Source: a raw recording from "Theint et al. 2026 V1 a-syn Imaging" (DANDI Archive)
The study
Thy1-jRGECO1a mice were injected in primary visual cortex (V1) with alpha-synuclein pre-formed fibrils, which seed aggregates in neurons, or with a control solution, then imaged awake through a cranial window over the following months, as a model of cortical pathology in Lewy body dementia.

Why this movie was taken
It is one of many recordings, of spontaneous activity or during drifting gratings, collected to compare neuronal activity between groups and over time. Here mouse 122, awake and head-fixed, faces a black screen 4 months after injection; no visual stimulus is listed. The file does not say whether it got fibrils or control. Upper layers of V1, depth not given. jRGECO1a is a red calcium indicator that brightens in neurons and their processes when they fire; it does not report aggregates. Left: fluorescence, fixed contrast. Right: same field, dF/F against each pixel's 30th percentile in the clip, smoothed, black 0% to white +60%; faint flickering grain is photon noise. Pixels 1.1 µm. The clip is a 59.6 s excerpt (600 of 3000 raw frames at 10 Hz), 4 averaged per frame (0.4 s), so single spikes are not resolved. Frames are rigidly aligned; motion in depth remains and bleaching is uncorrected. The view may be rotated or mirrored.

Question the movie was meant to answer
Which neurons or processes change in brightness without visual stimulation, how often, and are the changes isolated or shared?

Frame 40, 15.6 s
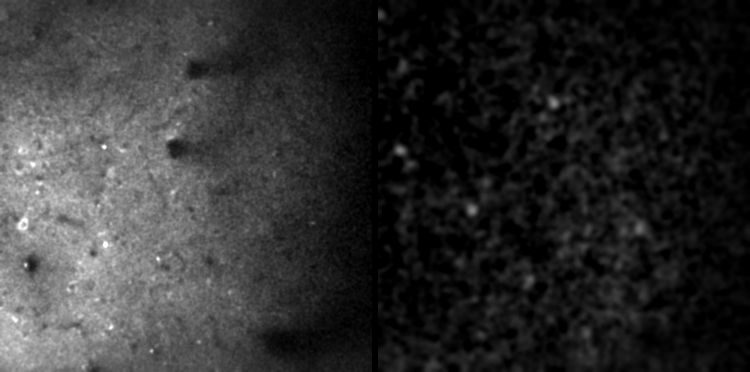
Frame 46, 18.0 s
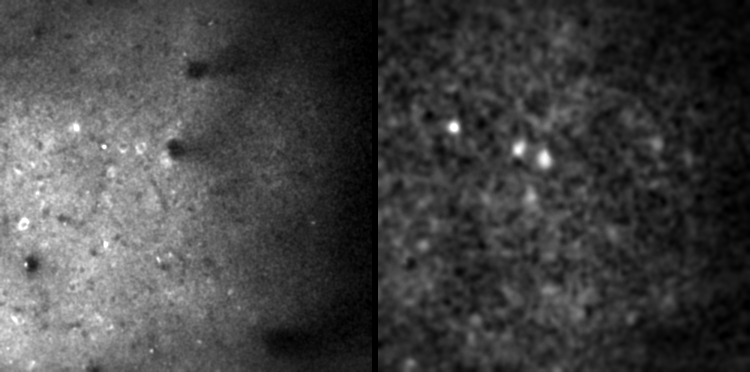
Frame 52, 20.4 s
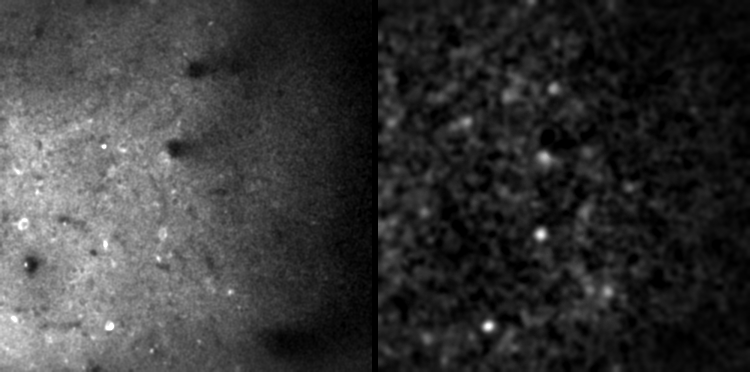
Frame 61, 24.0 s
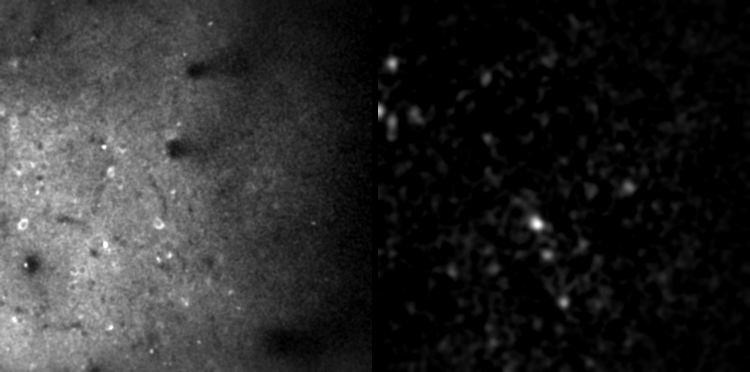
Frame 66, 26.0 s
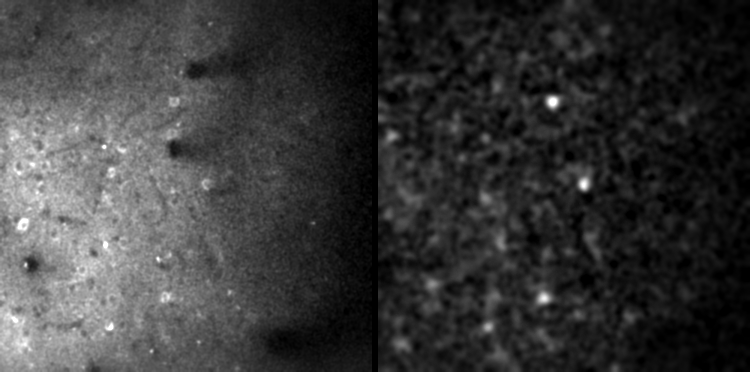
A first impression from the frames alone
The same widely spaced trio appears to be co-active at 13.6–15.6 s and again about 22 s later at 36.8–37.2 s. Seen: the same three positions are raised together at 13.6 s (edge member weak), at 15.6 s when they are the main sources in the close-up, and at 36.8–37.2 s (central member faint at first). A dim-side source at apparently the same place is raised at 13.6 and 37.2 s. The notes treat these as unrelated events. Inference: this may be a recurring ensemble driven by shared input. The summary's finding that the number of co-active cells fits independent timing does not test whether the same identities return. Membership is loose: the between-vessel soma fires without the central one at 26.0–27.2 s, and the central one fires without it at 11.6, 32.0 and 40.8 s. A repeated focal depth could also bring the same cells into view.

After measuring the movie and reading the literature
Returning trio of neurons probably not an ensemble
Three widely spaced nerve cells in one mouse's visual cortex do brighten together about 22 seconds apart, but they are active only while the whole picture is in one state (perhaps one depth), and two of them show no moment-to-moment link, so this one-minute clip does not show that they form a team.

First, what was not tested: depth was not measured, movement and pupil are unrecorded, and the remaining 2400 raw frames were unavailable. Recurrence outside this minute, and the cause of the slow epochs, stay open.

Seen: three ring-shaped cell bodies, 103-176 µm apart, brighten together at 13.6 s and at 36.8-37.2 s, and peak within one frame of each other near 15.6 s. Same-frame overlap occupies 3 of 150 frames, in 2 episodes. The dim-side companion is two sources, one up at 13.6 and 37.2 s, the other at 15.6 and 37.2 s.

Shifting whole traces makes the overlap look rare (p about 0.005). But the cells share a slow envelope (smoothed r 0.80-0.92, beyond all shifts), while faster fluctuations correlate 0.23, -0.04 and 0.36. Jitter that keeps the envelope gives p 0.03-0.26.

The envelope follows the picture. The main component of image structure outside detected cells steps at about 48.4 s, with an excursion at 18.8-22.4 s, and agrees across the field (r 0.92, 0.87). The trio is active in 0 of 56 out-of-state frames, and 0 of the 37 clearly displaced ones; no time shift reproduces that. Dark landmarks alone follow it too. At the between-vessel cell the tissue outline changes, which suggests a small depth change.

Against that reading: the other two cells' nuclear shadows stay visible while silent, 72 of 102 sources are active in both states, and single dark landmarks were inconclusive. Published work says cell bodies change relatively little over a few microns (PMC7318612). A behavioural state is therefore a live alternative or partner. Choosing cells that recur together also favours a shared envelope (247 of 457,310 trios do as well).

Within the permissive state, overlap is marginal: episodes p 0.08, frames p 0.03 (0.01-0.08 across thresholds and tolerance), uncorrected for choosing one trio among some 300,000. Edge and central cells show no fast link (-0.10), and 13,688 of 457,310 trios are at least as correlated. An adjacent pair visible by eye is recovered (0.56). Pair coupling, between-vessel with central (0.35) or with a dim-side source (0.56), may be real but was chosen afterwards.

Averaging four raw frames could merge separate onsets, and one minute in one optical plane gives few events and no check on axial motion. In other movies identity cannot be tested (0 of 5). Cells follow image structure beyond all shifts in 4 of 4 spontaneous movies, one narrowly, and in neither grating movie.

The preprint could not be opened and the injection group is unknown, so nothing bears on alpha-synuclein. Recurring V1 ensembles are known (PMC8376248). Shared slow epochs plus chance is the best reading, about 72%.

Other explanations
1) True recurring ensemble of A, B and C: about 10%. For: full-record p 0.005; in-state frames p 0.01-0.08 depending on threshold and tolerance; in-state trio r p 0.027; transients outlast one frame. Against: A-C fast r -0.10; episode counts p 0.06-0.26 under envelope-preserving or in-state nulls; 691 of about 302,600 trios reach the same count (shuffles mean 209, max 290).
2) Real pair coupling with A joining by chance: about 13%. For: B-C 0.35, B-D2 0.56 (rank 6 of 9720), C-D1 0.40, B-D2 still 0.44 after regressing static components, shift and population. Against: B-C falls to 0.19 there, chosen after the fact, and out-of-focus sharing is not excluded.
3) Frame-by-frame depth jitter producing the coincidences: about 5%. For: in-state detrended B and C follow the static component (-0.53, -0.46; -0.47, -0.46 with far pixels). Against: -0.08 and -0.16 with dark-only landmarks, opposite sign for A (+0.18), and frames 35, 40, 94 do not match each other in static structure.
4) Noise, display scaling, lateral shift, repeated frames: excluded as the main cause (z up to 17 in the fluorescence panel).
Behavioural state versus depth is treated inside the best explanation because neither was measured directly.

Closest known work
Nearest: PMC8376248 (opened at passages), Long-term stability of cortical ensembles. Same: awake mouse V1, spontaneous co-active groups that return, tested by circular-shift surrogates. Differs: GCaMP6, 5-min sessions, layer 2/3, tracked for weeks. Left as new after it: nothing on ensembles; only a caution for this clip that a full-record shift null can count shared slow epochs as co-activity.
PMC7318612 (opened at passages), z-motion correction: axial shifts of several microns in awake mice change ROI intensity and altered correlations with running. Differs: synapses with vessel dye; it says somata about 10 µm wide change relatively little with a few microns' displacement, which counts against a pure depth account.
PMC8643497 (opened at passages): PFF mice, S1, pairwise correlation unchanged when stationary, raised during whisking. PMC11785254 (opened at passages): enhanced population correlation by electrophysiology after PFF. Neither concerns a particular recurring group.

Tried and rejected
Full-record circular shift as the only test: rejected, destroys the shared envelope. Supervised epoch templates: in-sample, held-out epochs separate weakly. Seventeen dark landmarks singly: mean contrast change +0.6%, 18% with |r| > 0.6 against null mean 5%, max 18%, inconclusive. Static matching of frames 35, 40, 94: no resemblance beyond the sd. Threshold sweep 2-5 did not change the reading. Positive control: adjacent top-left pair seen at 42.4 s is recovered, co-active at frames 92, 107, 108, r 0.56. Processing: averaging 4 raw frames (0.4 s) can merge non-simultaneous onsets, so exact synchrony is untested; the 59.6-s excerpt (600 of 3000 raw frames) leaves 2-3 episodes and few state changes, so statistics are weak; rigid 2D alignment cannot remove axial motion in a single optical plane; there is no depth projection. The dF/F baseline (30th percentile per pixel) can exaggerate the right panel, but the changes are present in the fluorescence panel.

